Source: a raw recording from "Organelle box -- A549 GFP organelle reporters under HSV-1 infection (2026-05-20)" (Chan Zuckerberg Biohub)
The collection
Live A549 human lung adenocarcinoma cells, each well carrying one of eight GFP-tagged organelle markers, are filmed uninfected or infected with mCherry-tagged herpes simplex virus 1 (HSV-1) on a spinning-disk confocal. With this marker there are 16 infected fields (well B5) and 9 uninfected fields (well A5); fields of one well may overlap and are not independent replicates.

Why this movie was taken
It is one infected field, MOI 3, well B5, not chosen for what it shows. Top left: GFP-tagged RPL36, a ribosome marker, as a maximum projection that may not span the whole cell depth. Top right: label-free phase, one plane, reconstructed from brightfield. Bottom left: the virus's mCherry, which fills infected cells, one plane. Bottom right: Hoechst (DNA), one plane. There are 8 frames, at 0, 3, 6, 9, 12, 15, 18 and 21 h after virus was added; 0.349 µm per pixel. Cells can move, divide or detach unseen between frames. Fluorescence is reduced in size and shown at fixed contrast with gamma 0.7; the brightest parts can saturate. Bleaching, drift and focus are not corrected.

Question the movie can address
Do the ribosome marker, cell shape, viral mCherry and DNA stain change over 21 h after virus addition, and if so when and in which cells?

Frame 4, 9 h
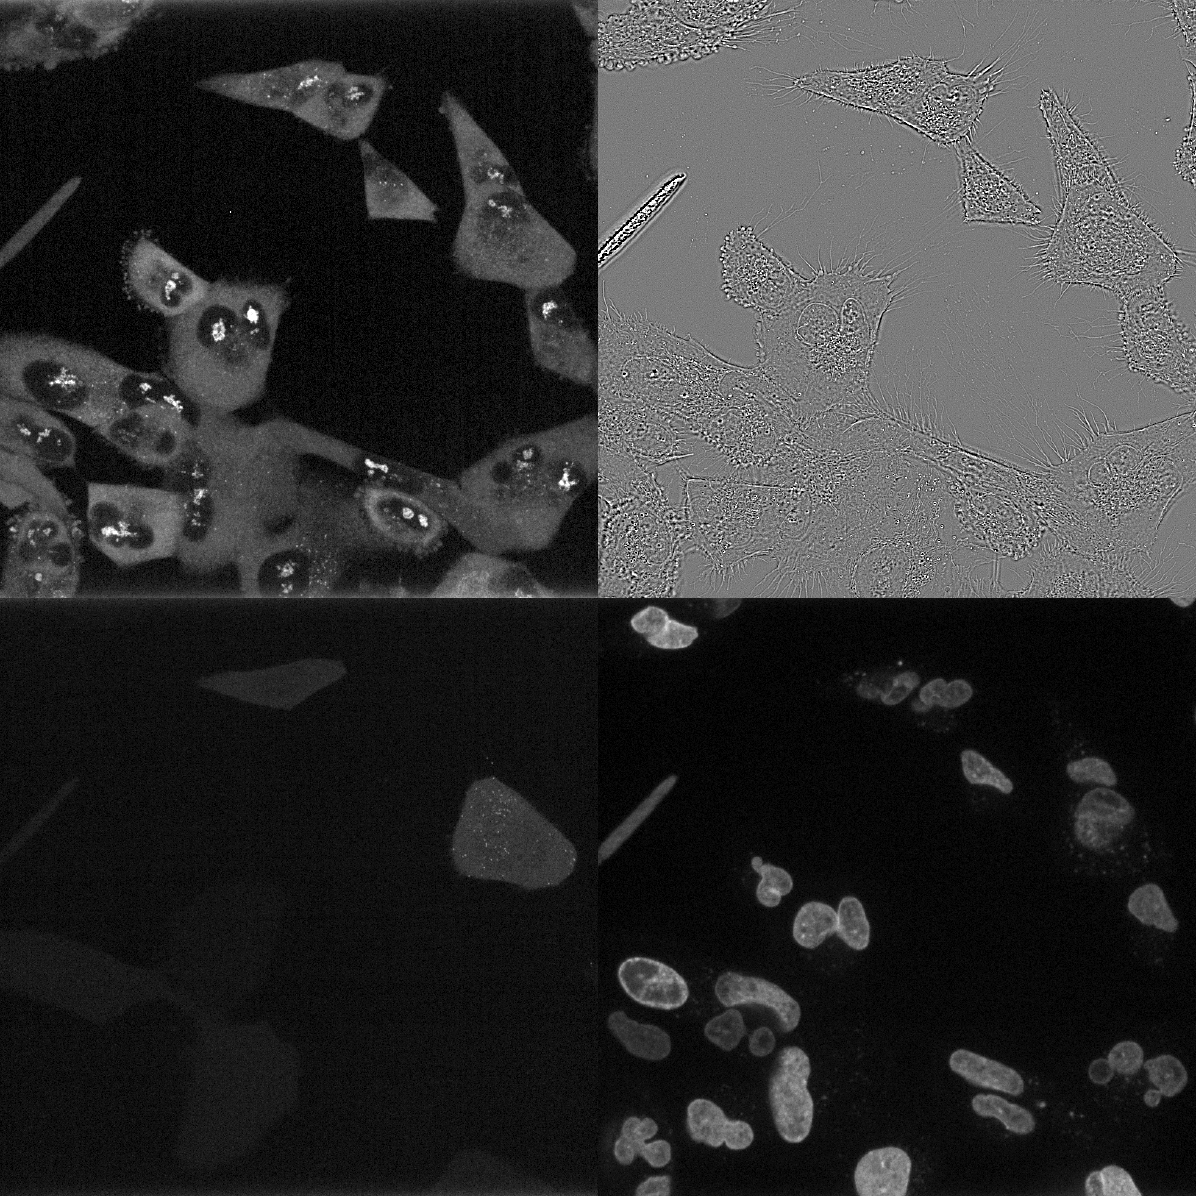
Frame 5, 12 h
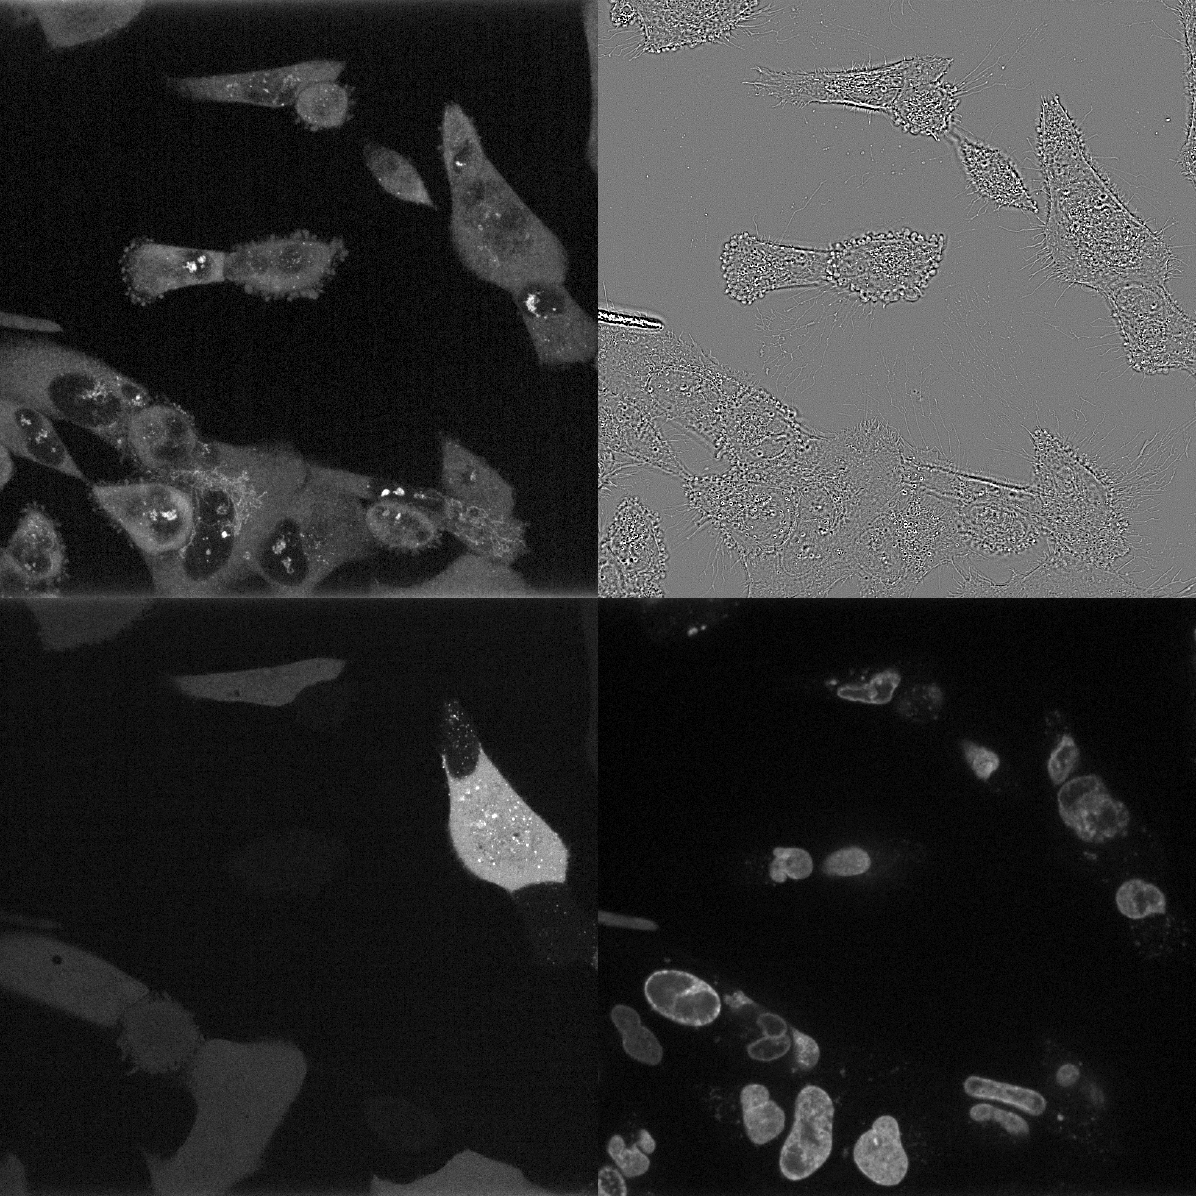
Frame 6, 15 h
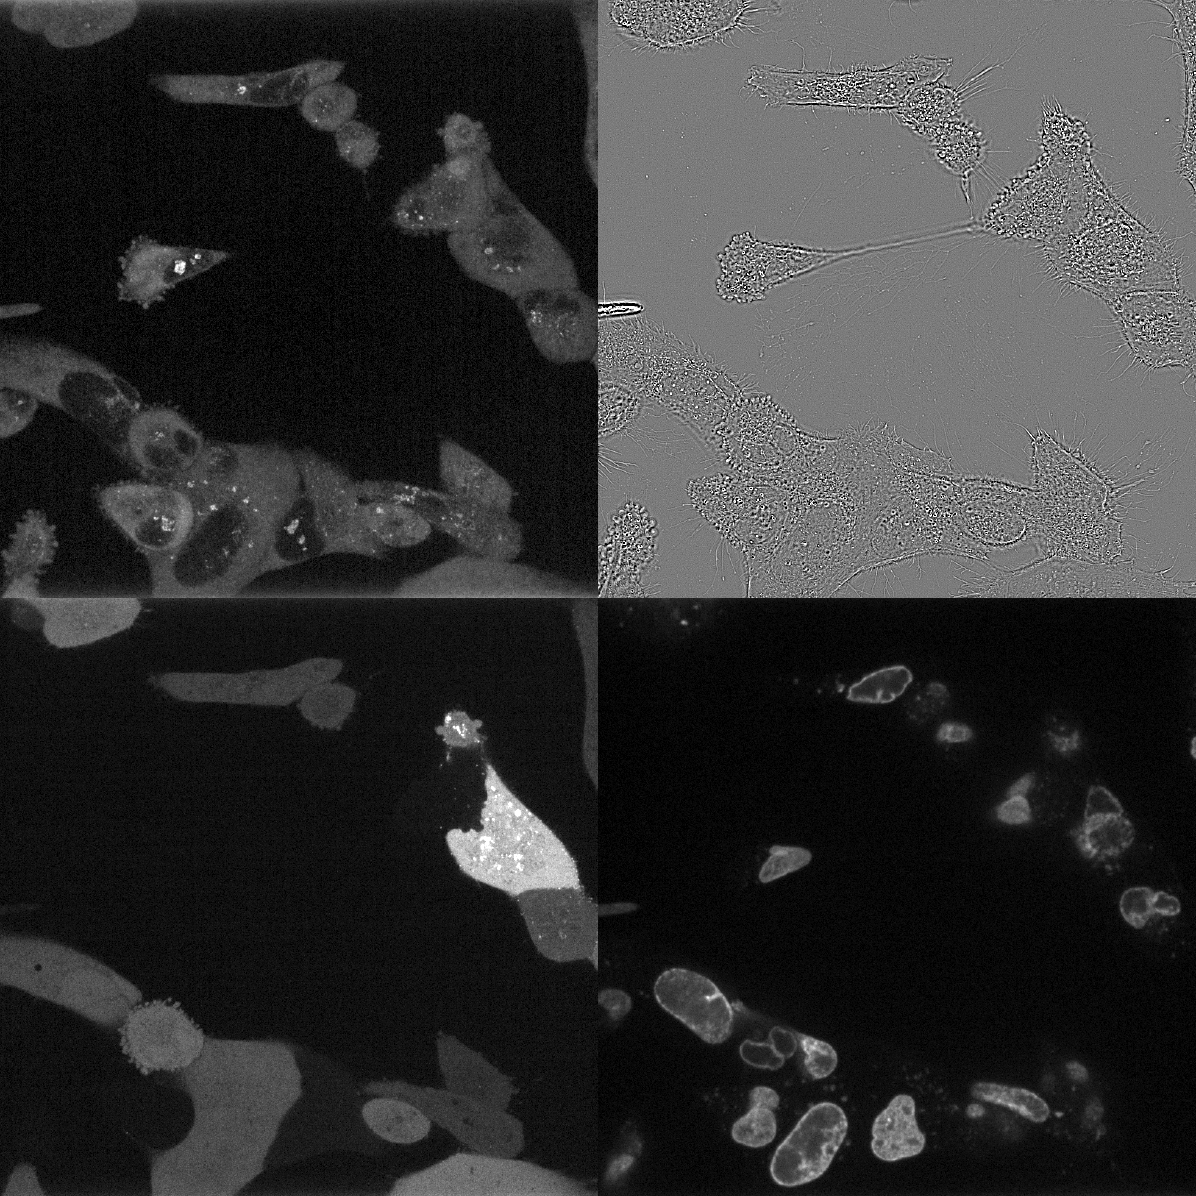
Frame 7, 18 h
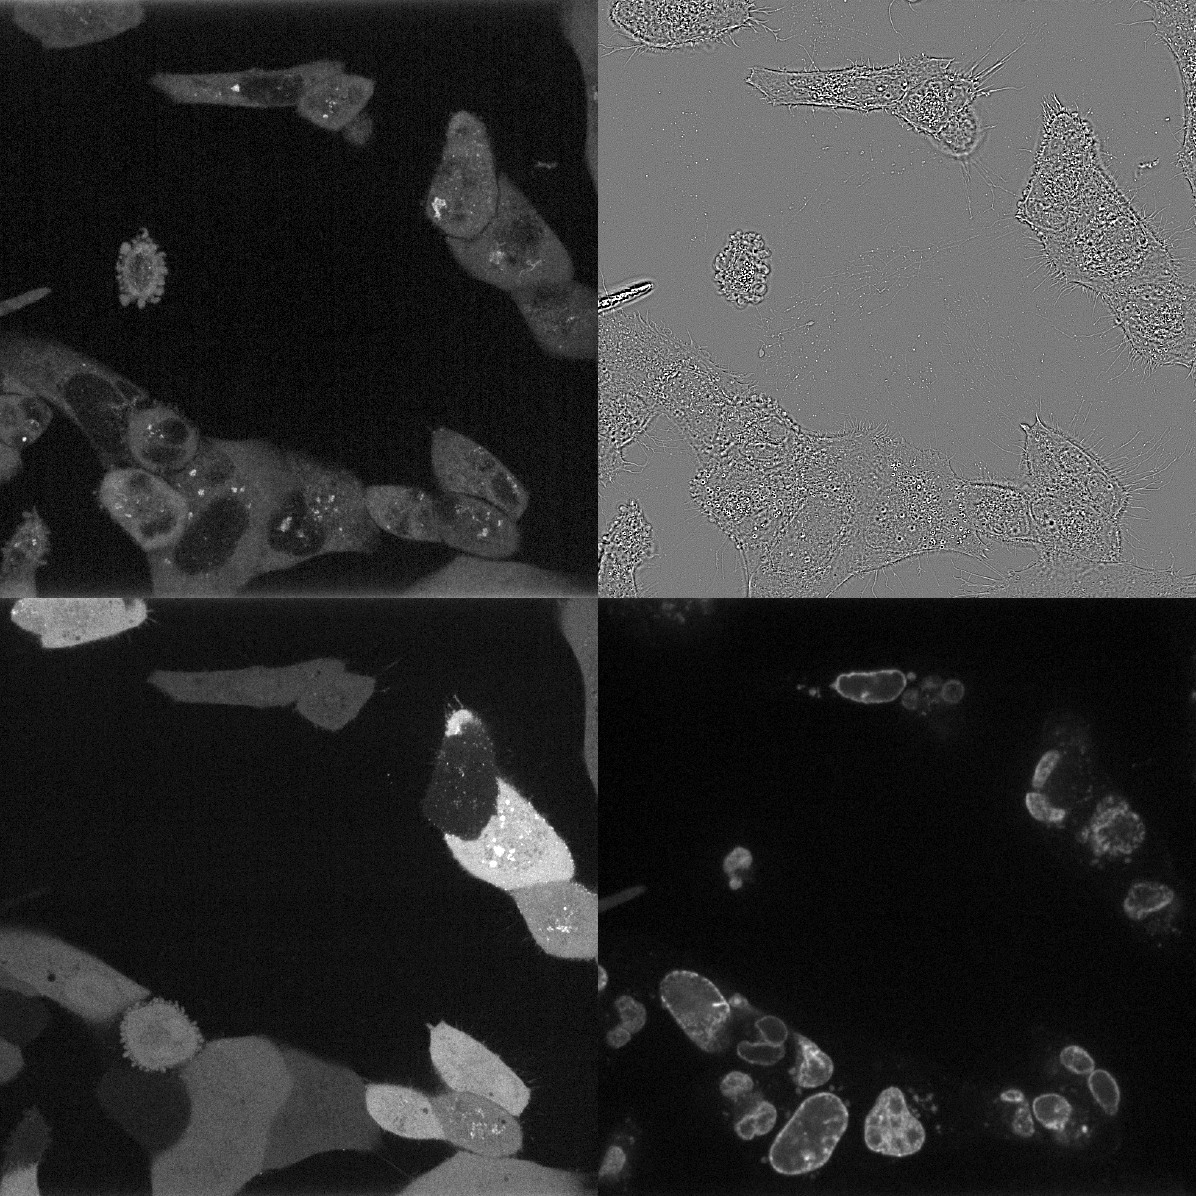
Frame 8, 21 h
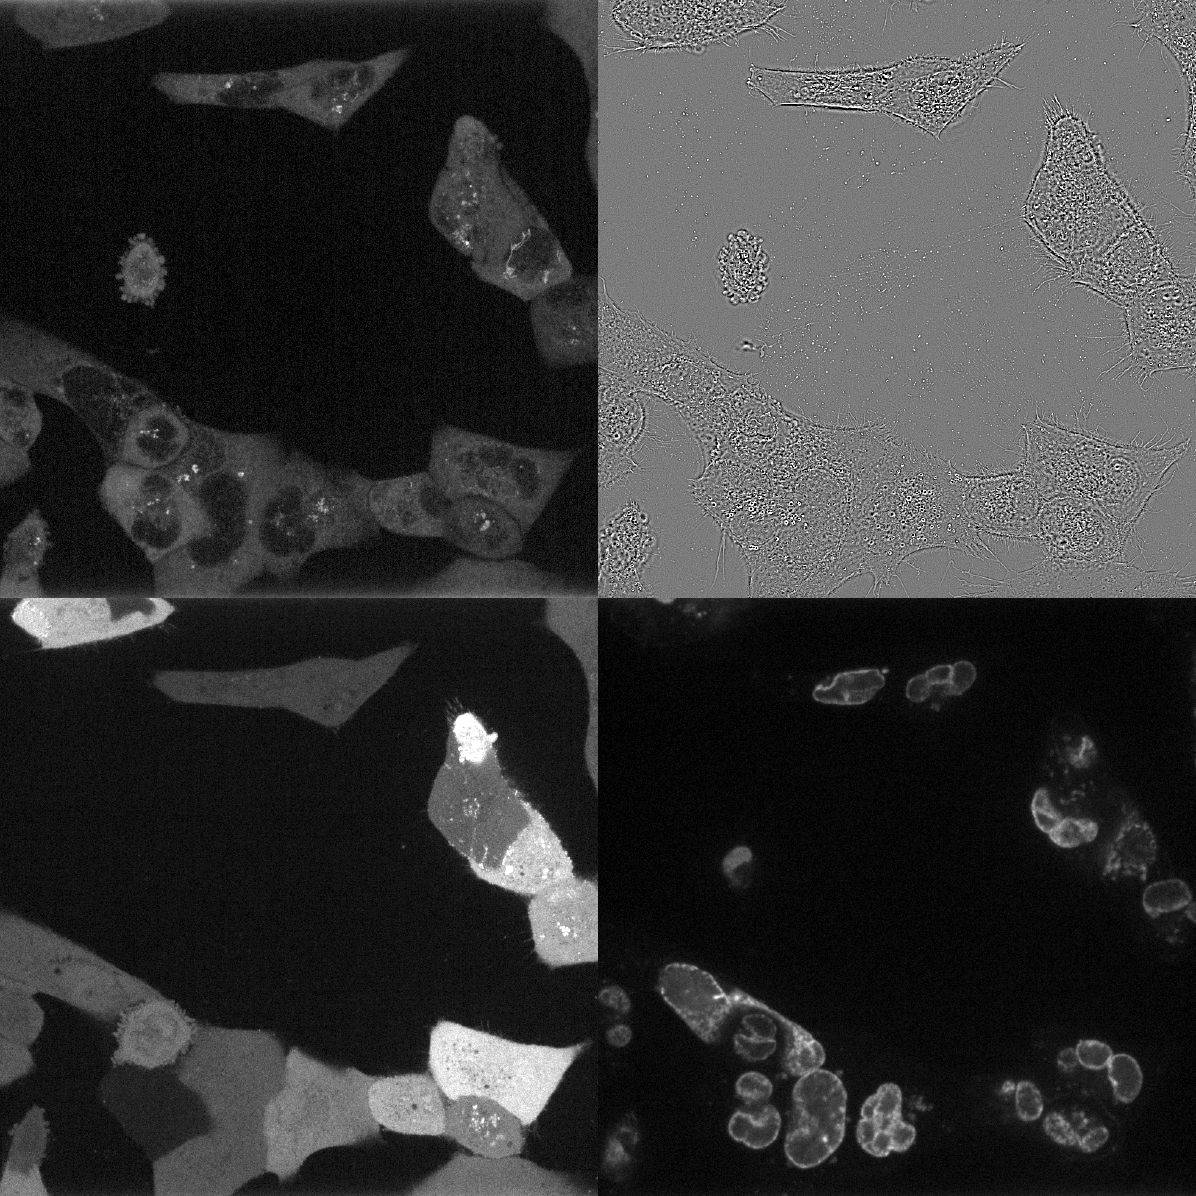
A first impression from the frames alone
Some late starters overtake early starters: early mCherry onset does not predict high viral reporter output. Seen: the tapered cell and several lower-cluster cells are mCherry-positive by 9-12 h, then rise modestly and stay grey to 21 h. Lower-right cells that are weak at 15 h are near the brightest in the field by 21 h. The brightest cell is an early starter that also rises steeply, so onset and rate look separable. The modest cells have rimmed, cleared chromatin, so low reporter need not mean little nuclear remodelling. Inference: these cells may have reached an early ceiling through shutoff of translation or precursor supply, their replication may be restricted, or the late cells may receive more genomes, for example by secondary spread. Bleaching, cell thickness and a single mCherry plane could distort levels.

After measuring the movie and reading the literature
Some late-starting infected cells outshine earlier ones
In one field of herpes-infected lung cells, 4 of 7 cells that switched on the virus's red reporter late ended brighter than 5 of 6 cells that started early, but across four fields early starters still tended to end brighter, so start time is a weak guide rather than no guide.

The general claim fails its test: over 44 tracked cells in four fields of one well, early mCherry onset does go with a higher level at 21 h, though loosely (rho -0.39; within-field permutation p=0.02). What survives is narrower. In the main field 4 of 7 late starters end above 5 of 6 early ones, and late exceeds early by more than 1.5-fold in 22 of 42 pairs. In the other three infected fields that is 13 of 84, and none in one field. The main field is therefore unusual within its well.

The named cells behave as described. The tapered cell is positive at 9 h and flat near 10 units from 12 h; two large lower cells end near 18. The lower neighbour of the brightest cell rises from 1.8 at 12 h to 54, and a lower-right cell from 5 at 15 h to 78. The brightest cell is early and steep. Not every detail fits: the lower-right oval is already 16 at 15 h, and three late cells end at only 3 to 29.

Could the data format have produced this? Gamma was undone, saturation only lowers the brightest cells, and moving the points changes nothing (22-23 of 42). Two uninfected fields show no positive cells. But mCherry is one plane, and GFP a projection that may miss depth. In-plane area times mean is mixed: the large early cell (262) beats two late cells (204, 145) and trails others. mCherry relative to GFP separates the four bright late cells from four of six early cells, not from the round cell or the saturated brightest one. So crossing in concentration is shown; crossing in total protein is only partly shown.

The best account is ordinary heterogeneity, with onset and rate loosely linked: gain over the 6 h after onset hardly depends on onset (rho -0.11). The mechanism is untested. Genome number, secondary spread, shutoff and division were not measured. Spread predicts a faster rise in late cells, which is not seen overall. Early shutoff is not a rule, since 14 of 19 early cells elsewhere reach 35 or more. Late cells are often still rising at 21 h, so elapsed time contributes to the correlation and final level is no plateau. Rimmed chromatin in modest cells is visual only, because my measure failed.

No paper comes with the record. PMC5671993 already states that onset is not always indicative of level although the two correlate, and PMC5161387 ties level to genome number. This is an A549 example of a known pattern.

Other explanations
None of these was directly tested: the needed tests are volume-integrated mCherry, a stain or count of genomes, and blocking of secondary infection, none possible from this movie.
1. Secondary spread giving late cells more genomes (contributing, about 30%; not exclusive). For: onset at 12-15 h is late enough; PMC6570482 checks and 11 h peaks probable secondary infections; one late cell touches the brightest cell. Against: late cells gain no faster (rho -0.11), and late cells in the other fields are mostly dim (3-19 in all 4 of one field).
2. Early ceiling by shutoff or stalled replication (about 20% for the tapered cell). For: flat from 12 h. Against: early cells in the other three fields reach 35-83 in 14 of 19.
3. Cell division halting reporter output, as in PMC5676043 (about 10%); division cannot be followed at 3 h.
4. Thickness, plane, volume or bleaching as the whole cause (about 20%). For: single plane, area x mean is mixed. Against: same-frame rises, mCherry/GFP separates late four from four of six early.
5. Tracking errors (about 10% for single lower-right cells, which move between frames).

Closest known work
Nearest: PMC5671993 (passages read): HSV-1 mCherry reporter, single-cell time-lapse. Says onset 'is not always indicative of the levels of expression' but that the two correlate (its Supplementary Figure 3, not seen). That is what I find; what is left as new is only the cell line and the longer, coarser time course.
PMC5161387 (passages read): early cells mostly stay high over 16-18 h; <10% switch between lowest and highest groups at MOI 100, less distinct at MOI 10; level correlates with replicating genomes (r 0.57 and 0.50). Vero, fibroblasts, high MOI.
PMC5676043 (passages read): lag, slope and total CFP vary widely (CV 0.34, 0.74, 0.88); about 10% slow or stop, largely explained by division. H1299, MOI 0.5, 12 h.
PMC6570482 (passages read): timing and rate vary; probable secondary peaks at 8 and 11 h. Fibroblasts, ICP4-YFP.
PMC10901367 (passages read): early-reporter time weakly predicts late-reporter time (R2 0.23 neurons, 0.22 Vero). Timing, not level.
PMC8100109 (passages read): poliovirus; start/midpoint and maximum/slope attributed to different causes.
PMC12153267 (listing only, not opened): late-protein level and progeny yield.

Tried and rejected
My first 41-cell set left out every late cell in one field; adding 4 raised the onset-final correlation from about -0.26 to -0.39, so the weaker figure and its interval are superseded. Still not every cell was tracked.
The first draft's 27 of 52 reversals came from a broader pair rule (any pair ordered at 12 h); 22 of 42 early/late pairs replaces it.
Nuclear rim/centre ratio: nuclei merged and uninfected nuclei changed too (0.19 to 0.37), discarded. Watershed areas merge the tapered cell with its neighbour and fail on very dim cells; a check only.
Saturation as the cause of crossings: it can only lower the brightest cells. GFP and mCherry at 21 h are uncorrelated (rho 0.02). One literature query was mostly off-topic.

